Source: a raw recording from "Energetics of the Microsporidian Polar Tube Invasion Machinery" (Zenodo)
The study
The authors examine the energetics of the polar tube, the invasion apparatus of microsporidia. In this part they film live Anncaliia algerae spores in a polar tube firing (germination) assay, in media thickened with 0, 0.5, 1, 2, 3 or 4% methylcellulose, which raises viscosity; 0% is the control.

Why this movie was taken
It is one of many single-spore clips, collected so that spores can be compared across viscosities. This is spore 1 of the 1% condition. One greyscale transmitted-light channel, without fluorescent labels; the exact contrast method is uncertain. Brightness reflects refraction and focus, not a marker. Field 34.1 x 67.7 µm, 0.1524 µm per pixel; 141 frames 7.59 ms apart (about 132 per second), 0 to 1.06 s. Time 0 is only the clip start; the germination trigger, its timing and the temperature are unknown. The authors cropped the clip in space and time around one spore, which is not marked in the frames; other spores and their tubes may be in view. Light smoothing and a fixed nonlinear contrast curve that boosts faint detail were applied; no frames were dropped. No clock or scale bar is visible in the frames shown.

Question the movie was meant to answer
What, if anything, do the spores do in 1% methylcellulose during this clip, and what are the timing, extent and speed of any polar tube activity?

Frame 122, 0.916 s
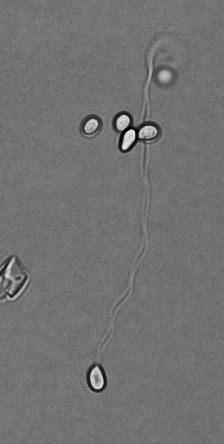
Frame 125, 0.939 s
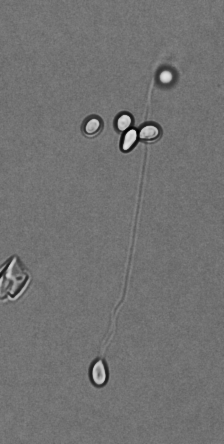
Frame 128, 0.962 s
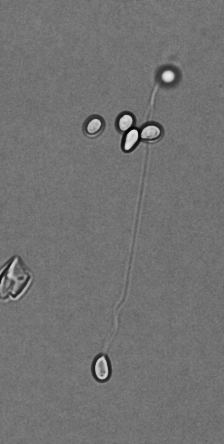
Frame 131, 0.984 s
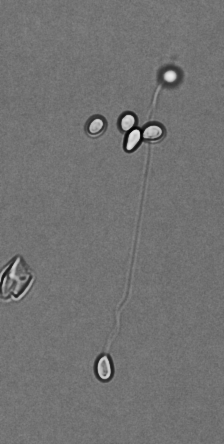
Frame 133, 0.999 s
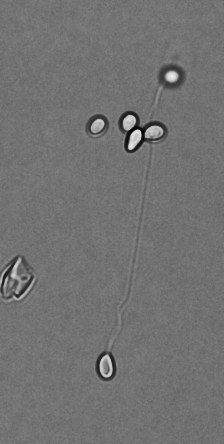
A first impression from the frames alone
Recoil may come mostly from the tube next to the spore, not from uniform shortening. Seen: the spore advances nearly 3 µm toward the tube after cargo appears. By eye, the bends nearest the spore shift along the tube axis by well under half of that, so the stretch between apex and bends seems to lose most of the length. Inference: if the whole tube contracted elastically against a cargo end that stays put, bends only about a fifth of the way along should move nearly as far as the spore. Local shortening near the spore, tube slipping back into the apical opening, or tilt of this stretch would each give the observed pattern. Straightening this stretch would lengthen its span, so that does not explain it. Earlier notes called this whole-tube tension, which may be too simple. The estimate comes from contact sheets, and a bend can move along the tube as it flattens.

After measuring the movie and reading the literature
Recoiling spore slides along a nearly stationary tube path
In two of two filmed spores that moved after expelling their cargo (six movies watched), the spore was drawn about 3 µm forward along its own tube while the tube's nearby curves stayed almost in place; which part of the tube actually shortened could not be measured.

Untested first: no mark rides on the tube, so its local shortening was not measured, and the out-of-focus distal hook could not be measured reliably. The claim that recoil comes mostly from the tube beside the spore is therefore neither shown nor excluded.

When an Anncaliia algerae spore has passed its cargo through the polar tube, the empty spore can be drawn forward along that tube. The first reader noticed that the nearest bends hardly follow it. That holds. After correcting a 14 px sideways stage drift, the spore advances 3.0 µm. The visible path from apex to row 320 falls from 47.0 to 26.9 px, most of the 26 px lost up to row 175. Bends move about 1-3 px while the spore moves 13; later tracking of the nearest bend is uncertain and suggests more movement. Static-phase noise is 0.14 px or less and a synthetic shift is recovered, with errors up to 4 px. Overlaid centrelines nearly coincide: the spore slides up a nearly stationary path.

The same appears in 2 of 2 recoiling spores, both in 1% methylcellulose, among six movies watched. In spore 6 the spore moves 3.0 µm without stage drift while the tube's waviness 10-15 µm ahead shifts -1 to +8 px of the spore's 39. A third cargo-releasing spore did not advance.

Cause is another matter. A bend is a place on a path, and tube can slide through it. If the path is held, by polymer, glass or the tube's own shape, shortening spread along the tube would look like this. A simulated limp filament in plain viscous fluid loses its bends early, so something probably holds the path; the model omits stiffness and walls. Against this reading, the middle tube is unchanged in shape during the slow pull, the cargo hardly moves, and the stub by the apex regains contrast in both spores. Local shortening or slippage into the spore remain open.

Projection could hide length by tilt, though steady spore focus makes tilt alone unlikely. Smoothing, contrast scaling and cropping would not move the spore against its bends.

The source passages I found treat ejection energetics, not recoil. Jaroenlak et al. 2020 report post-cargo shortening (3% in A. algerae, 24% in E. hellem), distributed in E. hellem, with segments contracting at different times. What remains new is the measured mismatch between spore and bend motion in two A. algerae spores. Marks fixed to the tube, imaged in 3D, would decide.

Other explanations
1) Local shortening of the proximal tube, bends being fixed points on it (about 28%). For: nearly static bends, late stub contrast, 20 of 26 px of visible loss below row 320. Against: apex-to-B1 must lose half or more while B1-B2 loses little; late B1 motion is uncertain. Untested: needs tube marks.
2) Tube slipping back into the apical opening (about 17%). For: gives static bends directly; structure inside the spore changes in frames 126-141. Against: that may be focus or emptying; Jaroenlak 2020 argues against it in E. hellem only. Untested here.
3) Projection tilt alone (about 5%). Against: spore focus unchanged, but tube height was not measured.
4) Limp filament contracting uniformly in plain viscous fluid (under 5%). In simulation its proximal bends largely flatten before the spore moves about 0.1 µm. The model lacks bending stiffness, walls and medium elasticity and ripples late, so it excludes only this limiting case.
5) Drift or tracking error (under 3%). Drift is along x, recoil mostly along y; spore 6 has no drift; controls pass.

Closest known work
Nearest: PMC7526891 (Jaroenlak 2020, passages opened). Post-cargo shortening at 3 s is 24% in E. hellem and 3% in A. algerae; in E. hellem it 'appears to be distributed across the length of the tube, as opposed to shortening due to retraction of the tube back inside the spore coat', and the S6 Video caption says segments contract at slightly different times. A. algerae waves flatten as cargo emerges and the tube end forms a hook. Same: post-cargo shortening, flattening, non-synchronous segments, distributed-versus-retraction question. Left as new: spore motion measured against bend motion, in two A. algerae spores at 7.6 ms.
PMC10931468 (V. necatrix, passages opened): tube shortens after cargo; protein wall proposed to recoil; no spatial map seen in the passages.
Frixione 1992 (not opened; cited by PMC7526891 for A. algerae shortening and wave flattening) may contain more.
PMC10942582 (source, passages opened): not found.

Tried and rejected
First centreline tracer jumped between the edges of the tube image; replaced. First spore-6 apex finder locked on the attached neighbour; replaced by template tracking, so no clean apex-to-bend length exists for spore 6. Spore-6 lag between x=270 and 330 was unstable (-7 to +19) on a nearly straight stretch and was discarded. The rerun trace failed at frame 211 (lag 40, centreline off by 57 px) and gave lag 8 at frame 208. Late B1 tracking is weak. Stub contrast cannot separate thickening from focus. My earlier statement that the hook loses as much as or more than the proximal stretch is withdrawn: it rests on a hand estimate.

